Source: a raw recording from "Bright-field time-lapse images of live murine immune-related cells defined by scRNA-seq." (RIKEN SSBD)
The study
The depositors filmed single live mouse cells in bright field, then isolated each with an automated cell picker and profiled it by single-cell RNA sequencing, which gave its type. One set covers three cell lines (T cell, leukemia, hematopoietic progenitor); the other covers primary peripheral blood mononuclear cells (CD4+ T, CD8+ T and B cells).

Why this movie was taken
It is one of many recordings in the primary blood set, pairing a live cell's images with its sequencing-defined type; it was not chosen for any event. The cell was typed as a CD4+ T cell. There is no label or reporter: grey levels are optical contrast and depend on focus. Nikon Ti2-E inverted microscope, 20x objective, one focal plane; 30 frames, 1 min apart, 0 to 29 min. The field is a 32 x 32 µm crop, enlarged 4x (bicubic) from 100 x 100 pixels to 0.08 µm per pixel, with one fixed contrast and no averaging or dropped frames. The crop appears to be re-centred on the cell in each frame (inferred), so travel across the dish cannot be read. No treatment, stimulus or control is recorded; medium, temperature and substrate are unknown.

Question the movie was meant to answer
What do this cell's shape, outline and internal texture look like over 29 min, and do they change?

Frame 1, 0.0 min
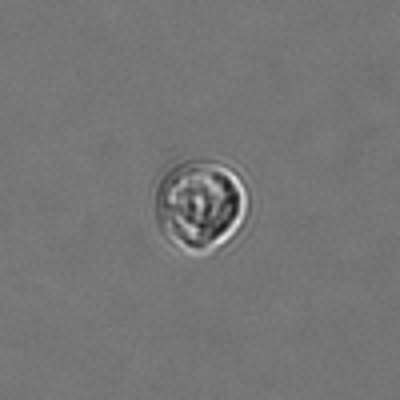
A single mouse CD4+ T cell from blood is alone in the field, its identity assigned afterwards by sequencing. In circulating T cells generally, a nucleus rich in condensed chromatin fills most of the volume, leaving a thin shell of cytoplasm with a few mitochondria and other organelles. Beneath the membrane, an actomyosin cortex keeps the cell round, and chemokine or antigen-receptor signals can break that symmetry, driving a protrusive front and a contractile rear (uropod). With no stimulus recorded, the movie asks how much this cell reshapes its surface and interior by itself over 29 minutes.

Now the cell is compact and nearly round, about 7 to 7.5 µm across, the size expected of a small, unactivated lymphocyte, though size alone does not prove quiescence. Its margin is smooth and continuous, without visible lamellipodium, blebs or trailing tail, so the cortex appears intact. One side narrows to a blunt corner, a mild asymmetry that could be a weak polarity, local cortical tension or contact with the substrate; one frame cannot separate these. The coarse interior mottling probably comes from chromatin clumps and overlying organelles, but without a label, and with contrast that depends on focus, I cannot draw the nuclear boundary.

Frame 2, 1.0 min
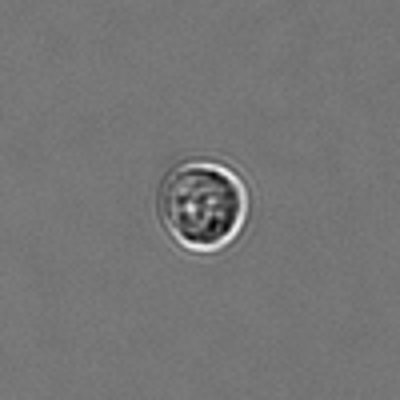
The T cell has rounded up within a minute: the blunt corner is gone and its outline is now close to a circle, while its width is essentially unchanged. The corner was therefore a short-lived feature rather than the start of a uropod, which weakens the weak-polarity reading. In animal cells generally, cortical actin turns over within a few tens of seconds (PMC6080608), so tension in the actomyosin cortex could have pulled the bulge back in that quickly. A loosely attached cell that rolled, hiding the corner from view, would look much the same.

The interior mottling has also rearranged, from curved bands to a few compact spots. Organelles can shift this fast, but condensed chromatin is unlikely to be reorganised wholesale in a minute, so rotation of the nucleus or whole cell, or a change in focal height, is more likely. The rim brightened around most of the margin at the same time, which favours some contribution from focus. No protrusion or bleb has formed.

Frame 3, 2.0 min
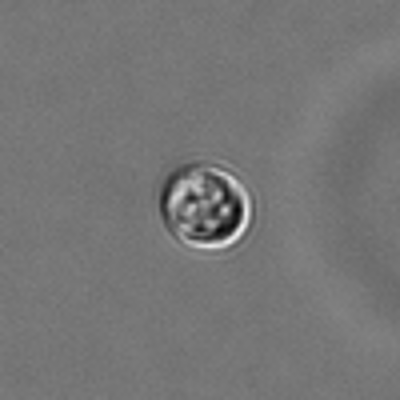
The T cell loses its roundness again within a minute, becoming an oval of about 7.8 by 6.5 µm with one flattened flank, although no front, bleb or constriction has formed. A second departure so soon after the corner at 0 min suggests that small shape changes recur, either because tension shifts around the cortex or because a slightly uneven cell turns to show another profile.

The interior is still changing: the earlier central spots have given way to several compact patches spread through the cell. A second wholesale change within a minute again fits rolling, nuclear rotation or a focal shift better than chromatin remodelling, though mitochondria and vesicles moving in the thin cytoplasm may contribute.

The margin has become more lopsided, with a dark crescent at one end of the oval facing the bright rim opposite. A thin cytoplasmic lip could look like this and would account for part of the extra length, but a broad, faint arc has also appeared beside the cell, probably an out-of-focus object that could be skewing the light, so I would not call the crescent polarity. The arc gives no evidence of contact with another cell.

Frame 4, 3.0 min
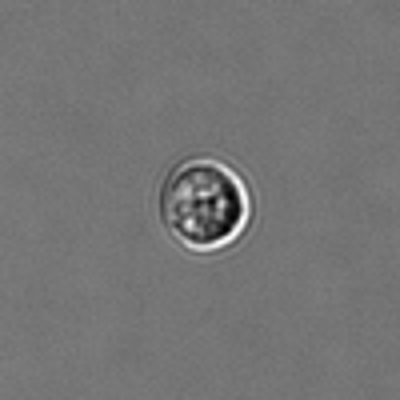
The T cell becomes rounder again, about 7.7 by 6.9 µm, as the flank flattened a minute ago fills out, and it still forms no projecting front or tail. The oval was therefore as short-lived as the first corner, while the interior pattern shifts again. The faint arc beside it has gone, but the margin remains lopsided, so the arc is now a poor explanation for that asymmetry.

The dark crescent has shrunk to a thin line enclosing a smooth sector, with the mottled body set slightly toward the opposite side. An off-centre nucleus beside a thin pocket of organelle-poor cytoplasm could produce this, and would be a mild internal polarity. However, the bright rim has kept roughly the same side while the interior pattern changed. Whole-cell rolling should tend to carry a cellular asymmetry round with it, so either the nucleus and organelles are moving inside a steadier cell, or the light is tilted and focus is drifting. The rim has also brightened and spread, which keeps focus in contention.

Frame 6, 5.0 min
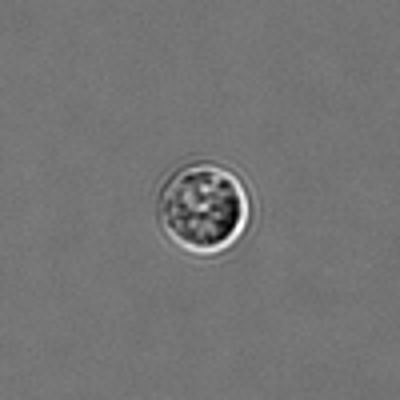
The T cell briefly lost its roundness and regained it within two minutes, so its cortex seems to deform slightly and recover without committing to a front or rear. At 4 min it was angular, with a blunt shoulder and flattened flanks; by 5 min it is nearly circular again, still about 7 µm across. Together with the corner at the start and the oval at 2 min, this suggests recurring small imbalances in cortical tension, or a slightly irregular cell tumbling. Focus alone should not produce a one-sided shoulder.

The smooth sector at the margin also came and went: it widened into a dark crescent at 4 min, and now mottling reaches almost to that edge. A lasting off-centre nucleus beside a cytoplasmic pocket is therefore less likely; a transient thin lip or a changing view of the cell fits better. The brightest rim stays on the same side throughout, strengthening the case that tilted light contributes to that asymmetry. The interior rearranged twice more, so individual organelles cannot be followed.

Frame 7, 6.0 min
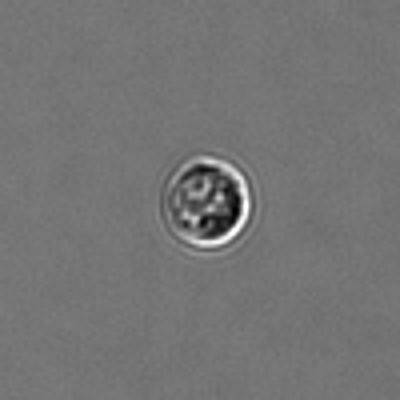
The T cell has lost its roundness again: one shoulder has pushed out into a low, blunt corner with a flattened flank beside it, making the cell slightly longer along that axis (roughly 7.4 by 6.8 µm). This is the fourth such departure, after those at 0, 2 and 4 min, so these small deformations recur. Local relaxation of the actomyosin cortex, letting cytoplasm bulge outward until tension returns, could produce it. A slightly irregular cell tumbling into a new view remains possible. The corner is too broad and shallow to call a bleb or a leading edge.

A smooth, dark, mottling-free pocket now lies just under the corner. It may be organelle-poor cytoplasm filling the bulge, which would link shape to interior, though refraction at a sharper curve could also darken it. The interior has regrouped into a hooked band around a dark spot, which I cannot assign to a nucleolus, chromatin or organelle. The brightest rim keeps its side, as tilted light would predict.

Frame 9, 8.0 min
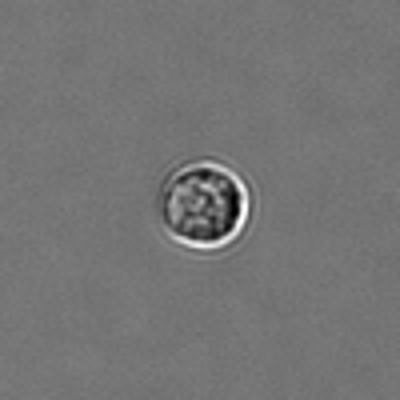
The T cell has taken back its corner and is nearly circular again at about 7 µm, so this deformation also reversed instead of growing into a front or uropod. The corner had largely gone by 7 min, although the cell was then still slightly oval (about 7.5 by 6.8 µm) with one straight flank, so the corner lasted no more than about two minutes. Such quick recovery fits a tense actomyosin cortex pulling a small bulge back in, although an irregular cell turning out of view would look similar. Only a slight flattening of one flank remains.

The smooth pocket under the corner vanished with it, and mottling reached that edge at 7 min. However, dark patches are back there now without a corner, which weakens my earlier link between a cytoplasm-filled bulge and the pocket. The broad dark band beside the brightest rim persists on one side while the interior changes again, as tilted light would predict, so I would not read it as polarity. Chromatin and organelles still cannot be told apart.

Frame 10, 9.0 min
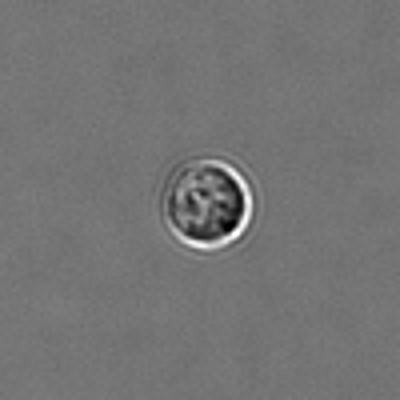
The T cell remains round at about 7 µm and relaxes the slight flank flattening left from its last deformation, so its cortex has returned to a nearly even outline without starting a front or uropod. Only a faint flattening of the margin remains, now next to a compact dark patch on the other side of the cell; it is too shallow to count as another deformation.

The broad dark band has thinned and its darkest part is now concentrated in that patch, while the rim keeps its bright side. Tilted light may set the overall lopsidedness, but I leaned on it too heavily for the band, because a fixed tilt alone would not redistribute the darkness. Shifting cytoplasm or organelles, a small cell rotation, or changed local curvature could. The central mottling also regrouped and the opposite rim faded, so some focal drift remains possible, and the patch cannot be assigned to an organelle.

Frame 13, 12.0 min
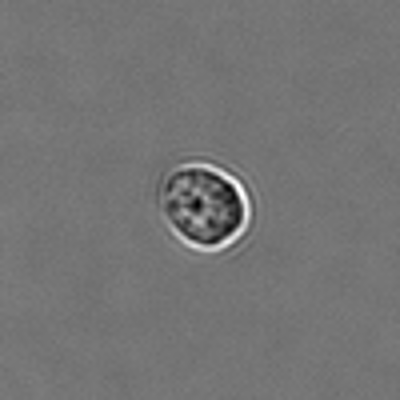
The T cell deforms twice in three minutes, along roughly perpendicular axes, and passes through a rounder state between them. At 10 min one flank flattens beside the dark patch, so the faint flattening I dismissed at 9 min was probably the start of this deformation. By 11 min that flank has rounded out, although a neighbouring one is already nearly straight; now this flank and the one opposite are both flattened, leaving an oval of about 7.5 by 6.7 µm, no more elongated than the oval at 2 min.

A single cortical bulge fits this two-sided flattening poorly. The cortex may be tightening around the cell's waist, or a slightly oval cell may be tumbling, showing its narrow profile from different angles. Either way, no uropod or lamellipodium marks a stable front or rear.

The dark margin spread into a thick crescent at 11 min and then thinned, so it is not a fixed polarity. A compact dark central spot now stands out, but it cannot be assigned to a nucleolus, chromatin or organelle.

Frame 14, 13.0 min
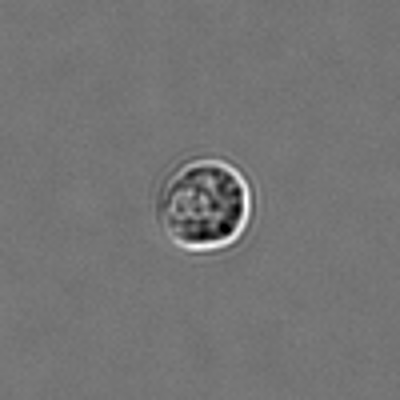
The T cell gives up its oval shape within a minute: both flattened flanks round out, but a different flank flattens next to a blunt corner, leaving a D-shaped cell of roughly 7 to 7.5 µm. If the cortex had been squeezing the cell's waist, that squeeze has already relaxed. Tension shifting around the cortex could flatten one flank after another, and an irregular cell tumbling could show the same sequence. No front or uropod has formed.

The compact central spot is gone, and a similar dark spot now sits near the margin about 3 µm away. Rolling could have carried it there, but one-minute sampling cannot show that they are the same structure. Dark material also borders the newly flattened flank, perhaps organelles or cytoplasm pushed aside, or simply refraction.

The bright rim has strengthened along that flank but still occupies the same half of the cell as before. A fixed tilt of the light therefore still explains which side is brighter, while local surface shape or cell orientation probably adjusts the brightness within it.

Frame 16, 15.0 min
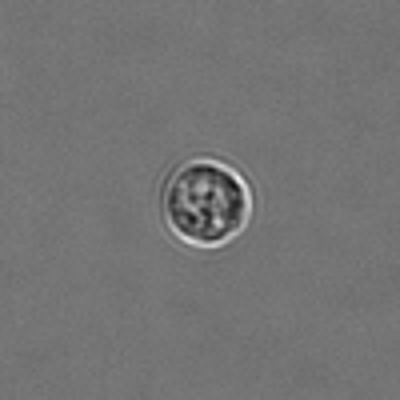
The T cell shifts its flattened flank partway around its margin and then mostly rounds up again, the same brief deformation and recovery seen before. By 14 min the blunt corner has been replaced by a straight facet with a corner at each end. By 15 min the cell is nearly circular at about 7 µm, but that facet has left a small, shallow dent.

The dent is new: earlier departures were bulges or flat sides, whereas a tense, pressurised cortex normally rounds a cell outward. A small patch of cortex may be pulling inward, or a low bulge may be rising beside it. A pre-existing fold tumbling into profile remains possible. It is too slight to call a constriction, and no front or uropod has formed.

At 14 min the brightest rim lay along the new facet, supporting the influence of local surface shape. The rim and interior are now more evenly contrasted, so focus may also have shifted, and no internal structure can be traced through.

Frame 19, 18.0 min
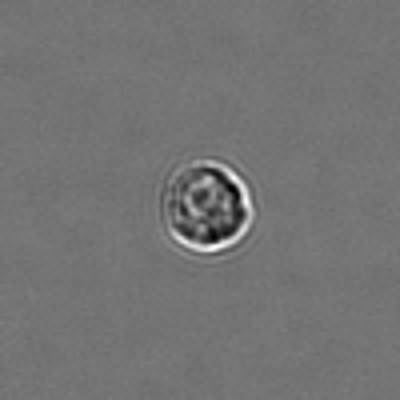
The T cell keeps flattening and rounding one part of its surface, with no deformation growing into a front or uropod. The dent seen at 15 min is gone by 16 min, replaced by a corner beside a flattened flank. At 17 min another flank flattens and the corner softens; by 18 min a neighbouring flank is flat and meets a small, blunt point.

All these changes fall within the same half of the cell, which could mean a locally more active or uneven patch of cortex, or a weak substrate contact there. However, that half is also where the rim is bright and the outline sharp; the opposite margin has been faint from the start, so small deformations there could go unnoticed. The clustering is therefore weak evidence against tumbling, which should bring irregularities to any side.

Dark material lies under the deforming side at 16 and 18 min, possibly displaced cytoplasm or organelles, possibly refraction. A dark central spot ringed by lighter material now appears; a nucleolus is conceivable, but it was not recognisable a minute earlier, so I leave it unassigned.

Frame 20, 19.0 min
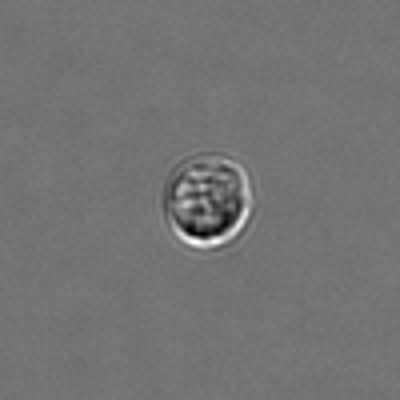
The T cell refills the flank that was flat a minute ago: it now bulges into a rounded shoulder, while a shorter stretch of margin beside it is straight. The cell is slightly oval, about 7.5 by 6.6 µm, without a front or uropod. The small point survives, blunter and in nearly the same place, so the visible reshaping remains on one side. This is compatible with a locally uneven patch of cortex or a weak contact there, but the opposite margin is too faint to exclude changes on it.

The dark band under the flattened flank faded as that flank filled out, as either displaced material flowing back or reduced refraction would predict. However, a thick dark crescent now lines a rounded margin, so flattening is not required for such darkness.

The ringed central spot has given way to crosswise bands, which weakens the nucleolus idea. The new pattern is not recognisably the old one turned within the image plane, so if the nucleus and organelles are turning inside a partly conserved outline, they must be rolling out of that plane. A focal shift would also alter the pattern.

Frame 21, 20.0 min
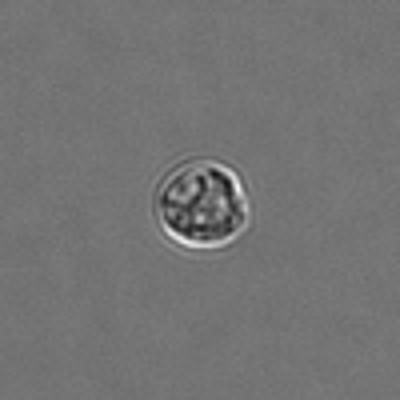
The T cell reshapes over most of its outline in one minute, from a slight oval to a rounded triangle about 7 µm across: it shortens along its former long axis and widens across it, so this is a redistribution of shape rather than obvious growth. The rounded shoulder has flattened again beside a blunt corner, close to the earlier small point. The roughly opposite flank has straightened too, which weakens my case for a single uneven patch of cortex. Tension changing at several places around the cortex, or an irregular cell turning, fits better. No front or uropod has formed.

The thick dark crescent has broken up, although the margin there stays rounded, while a dark band now follows the newly flattened flank. Inside, crosswise bands have given way to branching dark lines around paler areas. Chromatin clumps, nuclear folds or organelles could look like this, but such wholesale change in a minute more likely reflects rotation or a different focal plane.

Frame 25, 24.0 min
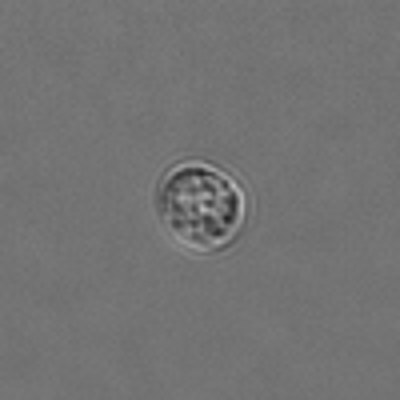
The T cell pushes out its most distinct bulge so far and takes it back within about two minutes, so its surface stays active without committing to a front or uropod. At 21 min the triangle has softened, though one flank stays straight and the opposite margin is too faint to follow. By 22 min a broad lobe stands out beside a shallow dent, with the flank on its other side flattened. At 23 min the dent has filled and a blunt point sits near it. By 24 min the cell is nearly round, about 7 to 7.5 µm across, with one flat flank ending in a low corner.

A bulge paired with a dent suggests cortical tension relaxing in one patch and rising next to it, letting cytoplasm shift sideways. This fits simple tumbling of a rigid oval less well, though a lobed cell turning remains possible.

Dark material gathered along one side at 21 min, and finer mottling now fills the cell. The rim has also dimmed progressively, to well under half its brightness at 16 to 18 min on the formerly bright side, so the cell's height relative to the focal plane is probably changing, and I would not read the new texture as chromatin reorganising.

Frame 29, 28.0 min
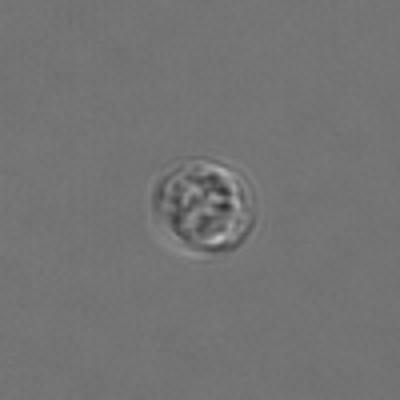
The T cell now makes its first clear protrusion, a broad, nearly smooth lobe, and largely withdraws it within a minute. It was compact at 24 and 25 min, apart from a smooth dark crescent along one flank at 25 min. A thin margin appeared along a different flank at 26 min, and by 27 min the lobe there extended about 2 µm beyond the mottled body, making the cell about 9 µm long. At 28 min the lobe has shrunk to a narrow lip and the cell is rounder, about 8 µm across.

The mottled body stays near 7 µm, so the lobe probably holds organelle-poor cytoplasm beside the nucleus. Actin could have pushed out a lamellipodium, or a weakened patch of cortex could have let a broad bleb swell out. The cell exceeds every earlier width, so a rigid, near-round cell tumbling no longer explains its reshaping easily. The margin, which had been fading, has also turned partly from bright to dark, so the cell has spread flatter or shifted relative to the focal plane. That could thicken the edge unevenly under tilted light, but is unlikely to make a lobe this deep on one side. Such a brief front is not yet stable polarity.

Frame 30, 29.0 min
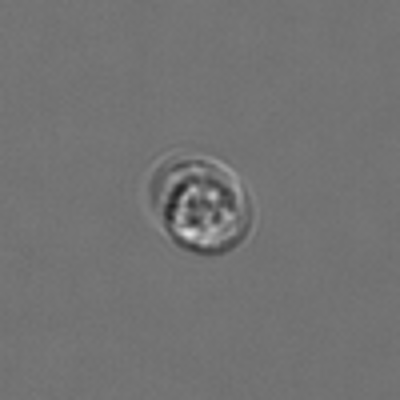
The T cell re-extends its surface within a minute, raising a broad, smooth lobe about 2 µm deep beside the mottled body, so the cell is again about 9 µm long by 7 to 7.5 µm wide. The narrow lip left at 28 min has largely withdrawn, and the new lobe stands well over a third of the way round the margin from the one at 27 min, toward the opposite flank. Only a thin smooth border was visible on this flank at 27 and 28 min, so the protrusive site has probably switched sides. A turning cell could carry one lobe there only with a large rotation in two minutes.

The mottled body looks more compact and sits away from the lobe, consistent with organelle-poor cytoplasm filling it. Nested contours at its base could be membrane folds or overlapping thin sheets, but may also be refraction. A sheet-like lamellipodium and a broad bleb remain indistinguishable. The margin away from the lobe is now dark rather than bright and internal contrast is stronger, so focus or cell height has changed, and I would not infer chromatin reorganisation.

Over 29 minutes, small reversible deformations gave way to larger protrusions. The movie ends before showing whether this front persists, and no uropod is visible.

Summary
In a CD4+ T cell, as known from other work, a nucleus rich in condensed chromatin (PMC11164909) fills most of the volume inside a thin shell of cytoplasm, and tension in the actomyosin cortex draws the cell toward a sphere (PMC10225623) unless protrusion or local weakening breaks the symmetry. For about 25 min this cell stayed compact, roughly 7 µm across, while low corners, flat flanks and shallow dents came and went within a minute or two (0, 2, 4, 6, 10 and 12 to 23 min). It was an oval of about 7.8 by 6.5 µm at 2 min, nearly circular at 5 min, and a milder oval of about 7.5 by 6.7 µm at 12 min. Shifting cortical tension probably drove these changes, though an irregular cell tumbling could explain many of them. From 26 min a smooth margin appeared. It became a lobe making the cell about 9 µm long at 27 min and shrank at 28 min, and a lobe stood out toward the opposite flank at 29 min. The lobe probably holds organelle-poor cytoplasm. No uropod or lasting front was seen.

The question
The movie answers the question partly. Shape and outline are answered fairly clearly: the cell is small and near-round, with a margin that deforms slightly and recovers (corner at 0 min, oval at 2 min, circle at 5 min, shouldered oval at 19 min), then raises broad lobes at 27 and 29 min. One side of the margin is faint throughout, so small deformations there may have been missed. Internal texture is coarse and mottled and differs in nearly every frame, but what changes inside the cell is not answered. Chromatin, nuclear edge and organelles cannot be told apart, and out-of-plane rotation or focal drift could rearrange the pattern. The rim faded from about 20 min and was partly dark by 27 to 29 min, so focus or cell height changed too. The cause of the late protrusions, and whether they persist, remain unknown.

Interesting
First, the cell moved from small deformations to micrometre-scale lobes after about 25 min. This could mean delayed attachment, spreading or the start of polarisation, or a stress response. I am fairly sure of the shape change, but not of its cause. Of two other CD4+ T cells from the same set, one stayed round for its whole recording and one became markedly elongated after about 22 min, so such a late change is neither universal nor unique to this cell. Longer recordings on adhesive and non-adhesive surfaces, with a viability dye and height imaging, would separate the causes.

Second, the lobe withdrew and one reappeared well over a third of the way round the margin between 27 and 29 min. The protrusive site may switch sides before a front stabilises, or one lobe may be carried round by a large turn of the cell; my confidence in switching is moderate. Imaging F-actin and membrane in three dimensions every few seconds would distinguish these and separate a lamellipodium from a bleb. Arp2/3 and myosin inhibitors would test the mechanism: in cultured primary CD8+ T cells, lowering Arp3 disrupts lamellipodia and favours blebs (PMC7028084).

Third, the interior pattern rearranged within single minutes even when the outline changed little. Turning within the image plane does not convincingly account for it in this cell, whereas a round sister CD4+ T cell turned visibly in its plane between some frames. The nucleus or whole cell may be rolling out of the plane, but focus makes this tentative. A DNA dye, surface-bound beads and z-stacks would test it.

